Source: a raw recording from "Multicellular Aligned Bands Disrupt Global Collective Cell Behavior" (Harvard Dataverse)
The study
The authors confine cells to small circular islands of collagen printed on soft gel and study their collective behaviour. The archive holds three separate experiments: untreated islands imaged daily, shorter time-lapses, and islands depleted of calcium.

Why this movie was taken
It is one of many untreated islands imaged about daily, a collection that follows islands in standard medium (DMEM, 10% FBS) over culture days 1-4. Cells are primary pig aortic valve interstitial cells (inferred from the paper; files are unlabelled). The island is nominally 400 µm across, on a ~20 kPa polyacrylamide gel. Grey is 10x phase contrast, about 1 µm per pixel (inferred); there is no fluorescent marker. One panel, four frames: 0, 27.4, 50.8 and 80.1 h; the first is about 24 h after seeding. Single cells cannot be followed between frames. The island was relocated and cropped each day, so focus, contrast and position vary; any black margin is outside the camera field. Frames were background-divided and shown at one fixed contrast. Per the paper, medium was changed every 48 h and a caspase dye (not shown) was added before imaging.

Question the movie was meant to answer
How, if at all, do the cells' coverage, shape and arrangement on a confined island change over four days of culture?

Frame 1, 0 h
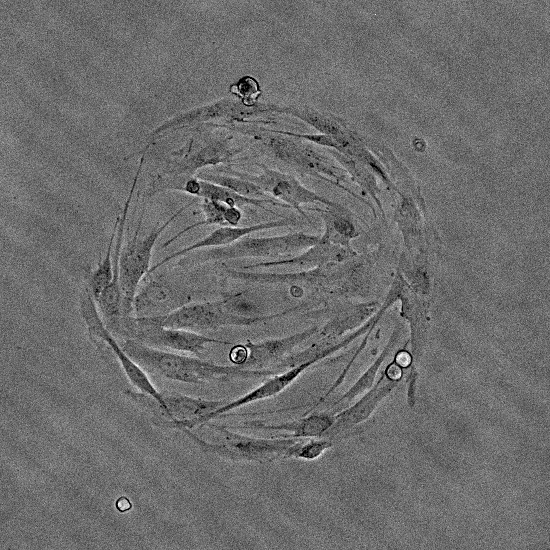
Valve interstitial cells are the fibroblast-like cells that maintain the collagen-rich matrix of the heart valve leaflet. In other work, they grip matrix through integrin adhesions, pull on it with actomyosin stress fibres, and can become more contractile myofibroblasts on stiff substrates or under TGF-β. Here collagen supplies adhesion only within a disc, while the surrounding polyacrylamide resists attachment, so the cells must share a fixed area and balance their pulling against a compliant gel and their neighbours. The experiment asks whether proliferation, contraction or cell loss changes that arrangement over four days.

About a day after seeding, the cells have attached, spread and already read the boundary. Those at the rim bend along it as thin arcs, whereas many interior cells lie roughly parallel across the disc, a common compromise between edge guidance and neighbour alignment. Most are long spindles or broad, thin cells with tapered ends, and one slender cell stretches like a chord toward the right rim, probably under tension. Coverage is extensive but loose, with pale areas between cell bodies that may be bare collagen or very thin lamellae. A few round, refractile cells, including a touching pair near the rim, could be dividing, dying or poorly attached; phase contrast alone cannot decide.

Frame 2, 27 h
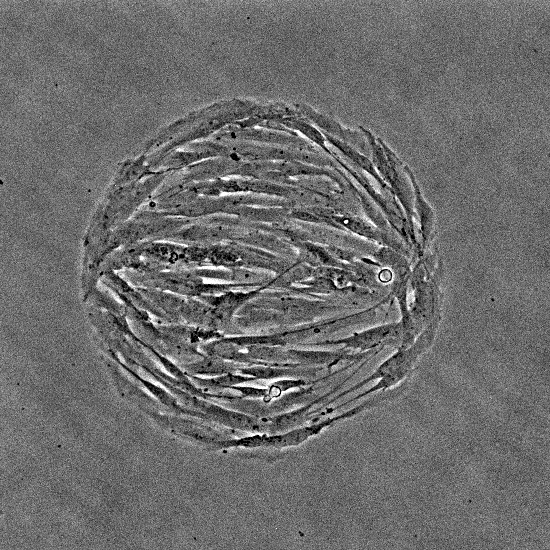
The cells have packed the island: about a day later more and somewhat narrower spindles lie side by side, the rim has thickened, and the loose pale areas of the first day have shrunk to thin slits. Proliferation in serum is the likeliest cause, since the surrounding gel resists attachment and daughters must mostly share the disc, although no division is caught and late attachment or cells piling up could contribute. The gain is moderate rather than a multiplication: a line across the central cells crosses roughly 10-20% more borders than before. The outline is almost unchanged, about 350-360 µm across, so the layer gains density rather than area and its edge adhesions are holding.

Order has sharpened as the layer filled. Most interior cells now run nearly parallel across the disc, though a thin process still crosses the grain, while rim cells, stacked several deep, arc around it and converge at two opposite poles. Spindle-shaped cells in small discs commonly settle this way, like a liquid crystal: neighbours align, the rim bends them, and the mismatch is pushed to two defects [PMC8767198]. Crowding is the probable driver and contraction along the shared axis may help, but neither is isolated here. The few round cells are still ambiguous.

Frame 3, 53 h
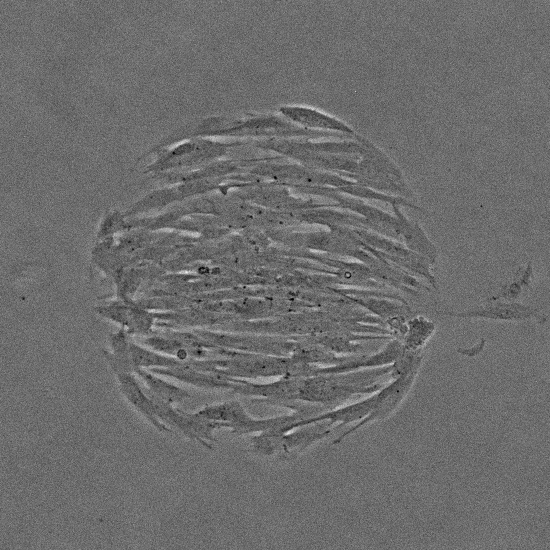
The layer stays packed and strongly aligned, but its margin has become uneven. Interior spindles still run side by side across the disc, as parallel as a day earlier, and converge on the two poles, so the order persists despite likely turnover. The rim has changed more: the deep stack of arcs beside the right pole has thinned, fewer rim cells follow the boundary, and the left and lower edges are notched, with tapered cell ends jutting out. Edge cells have probably lost or shortened some attachments as tension along the shared axis concentrates at their ends, although cell loss would look similar.

At the right pole, a compact granular mass, its darker part roughly 25-30 µm across, now sits where cells converge. It could be dying cells, a retracted cell or cells pulled together; in other layers, cells at such defects can be compressed and extruded by apoptosis [PMC8478414], but phase contrast cannot decide here. Just beyond it lie a faint spindle, with a thin process reaching back toward the island, a second flat cell, apparently with a nucleus, and a smaller crescent-shaped piece. The surrounding gel is therefore not an absolute barrier; stray collagen or cell-deposited matrix may support them, and whether they came from the island is unknown.

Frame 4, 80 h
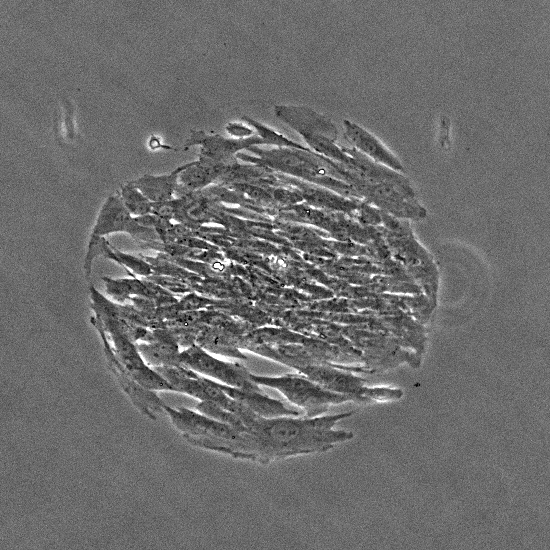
The layer has become uneven, with a tightly packed core inside a looser, remodelled margin. Through the middle, the spindles look shorter and more tightly packed than larger cells near the edge in the same view. A line across the core, however, crosses about as many cell borders as at 51 h, so further crowding since then is not established and sharper focus may account for much of it. Proliferation, shortening by contraction or layering could each make such a core. The cells still share an axis nearly as strongly as before, now tilted by about 12°.

Toward the left and lower rim, the cells separate around smooth, lens-shaped gaps, as if pulled apart along their sides. Contraction into the core or local cell loss could open these gaps. The upper-left and lower-right margins are indented and blunt cell ends face the edge, yet a thin arc of cell now spans the left pole, which was notched at 51 h, and a broad cell lines the bottom. The margin is therefore being lost in places and re-covered in others. Beside the upper-left indentation a rounded, refractile cell lies off the island with a thin thread pointing back to it, and a few thick edge cells carry bright halos; this suggests local retraction or detachment, though none is caught in the act.

The right-pole mass and the outlying cells are gone, shed or moved, and the convergence there has loosened. Refractile bodies over the core may be dying cells, but phase contrast cannot confirm it.

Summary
Valve interstitial cells attach to the collagen disc and align with their neighbours, while the surrounding gel largely confines them; they probably also pull on it, but force was not measured. At 0 h, about a day after seeding, they covered the island loosely: rim cells arced along the boundary and many interior spindles already lay across it. By 27 h more and somewhat narrower spindles filled most of the space, probably through proliferation. Interior cells ran nearly parallel, and stacked rim cells converged at two poles.

At 51 h that axis persisted, but the rim arcs had thinned and the edge was notched. A granular mass sat at the right pole, and a spindle and a second flat cell lay outside the island. By 80 h small, crowded cells filled the core, while the left and lower regions held larger cells around open gaps. The axis had tilted by about 12°, one notched pole had been re-covered, other edges were indented, and the mass and outlying cells were gone. Contraction, cell loss and rearrangement could all have contributed; death was not measured either.

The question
The movie answers this partly. Coverage rose from loose (0 h) to nearly complete (27 h), stayed high but lost some edge at 51 h, and was uneven at 80 h, with gaps and an indented margin; the overall width stayed near 350-360 µm. Cells went from broad or long spindles to packed, somewhat narrower ones, then to short-looking core cells and larger marginal cells, although the number of cells across the core did not clearly rise after 51 h. Arrangement changed from partial alignment to a two-pole pattern by 27 h. The interior axis then stayed about equally strong, while the rim cells followed the boundary less at 51 h and much less at 80 h. Three sister islands also filled by 27 h, and two of them showed a packed, aligned core with gaps near the margin at 80 h. The third, a larger island, had torn open by 51 h and was recorded at 80 h as one compact mass. Daily sampling and variable focus leave the causes open.

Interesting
1. The granular mass lay where aligned cells converge (51 h) and was absent at 80 h. A similar mass sat at one pole of a sister island at 51 h, and others bordered the holes in the torn island. Such places may compress and expel cells, or simply gather retracting ones. Confidence is low to moderate for the location and low for the mechanism, since medium change could also remove loose cells. Time-lapse with nuclear and caspase labels, mapped against alignment across many islands, would test this.

2. The core and margin differ at 80 h: small crowded cells beside larger cells around gaps. Core growth or layering, or tension opening the margin, could explain it. The sister that ended as a compact mass makes contraction winning over adhesion plausible; confined rat fibroblasts grow more compact on discs and retract into aggregates on soft substrates [PMC8478414]. I am fairly confident of the difference, which recurs, but not of its cause. Confocal nuclear counts, EdU and traction maps with and without blebbistatin would separate these.

3. Rim cells follow the boundary less after 27 h; by 80 h several upper-right cells meet it obliquely, with blunt ends. Neighbour alignment, perhaps stabilised by deposited matrix, may now outweigh edge guidance, or inward contraction may turn rim cells, as in those rat fibroblasts, whose rim shifts from circumferential to radial when contractility and cell-cell adhesion are intact. Confidence is moderate for this island but low as a general rule: one sister kept most of its rim order and another lost and regained it. Staining fibronectin and collagen daily, then removing the cells and reseeding, would show whether matrix holds the axis; blebbistatin would test contraction.

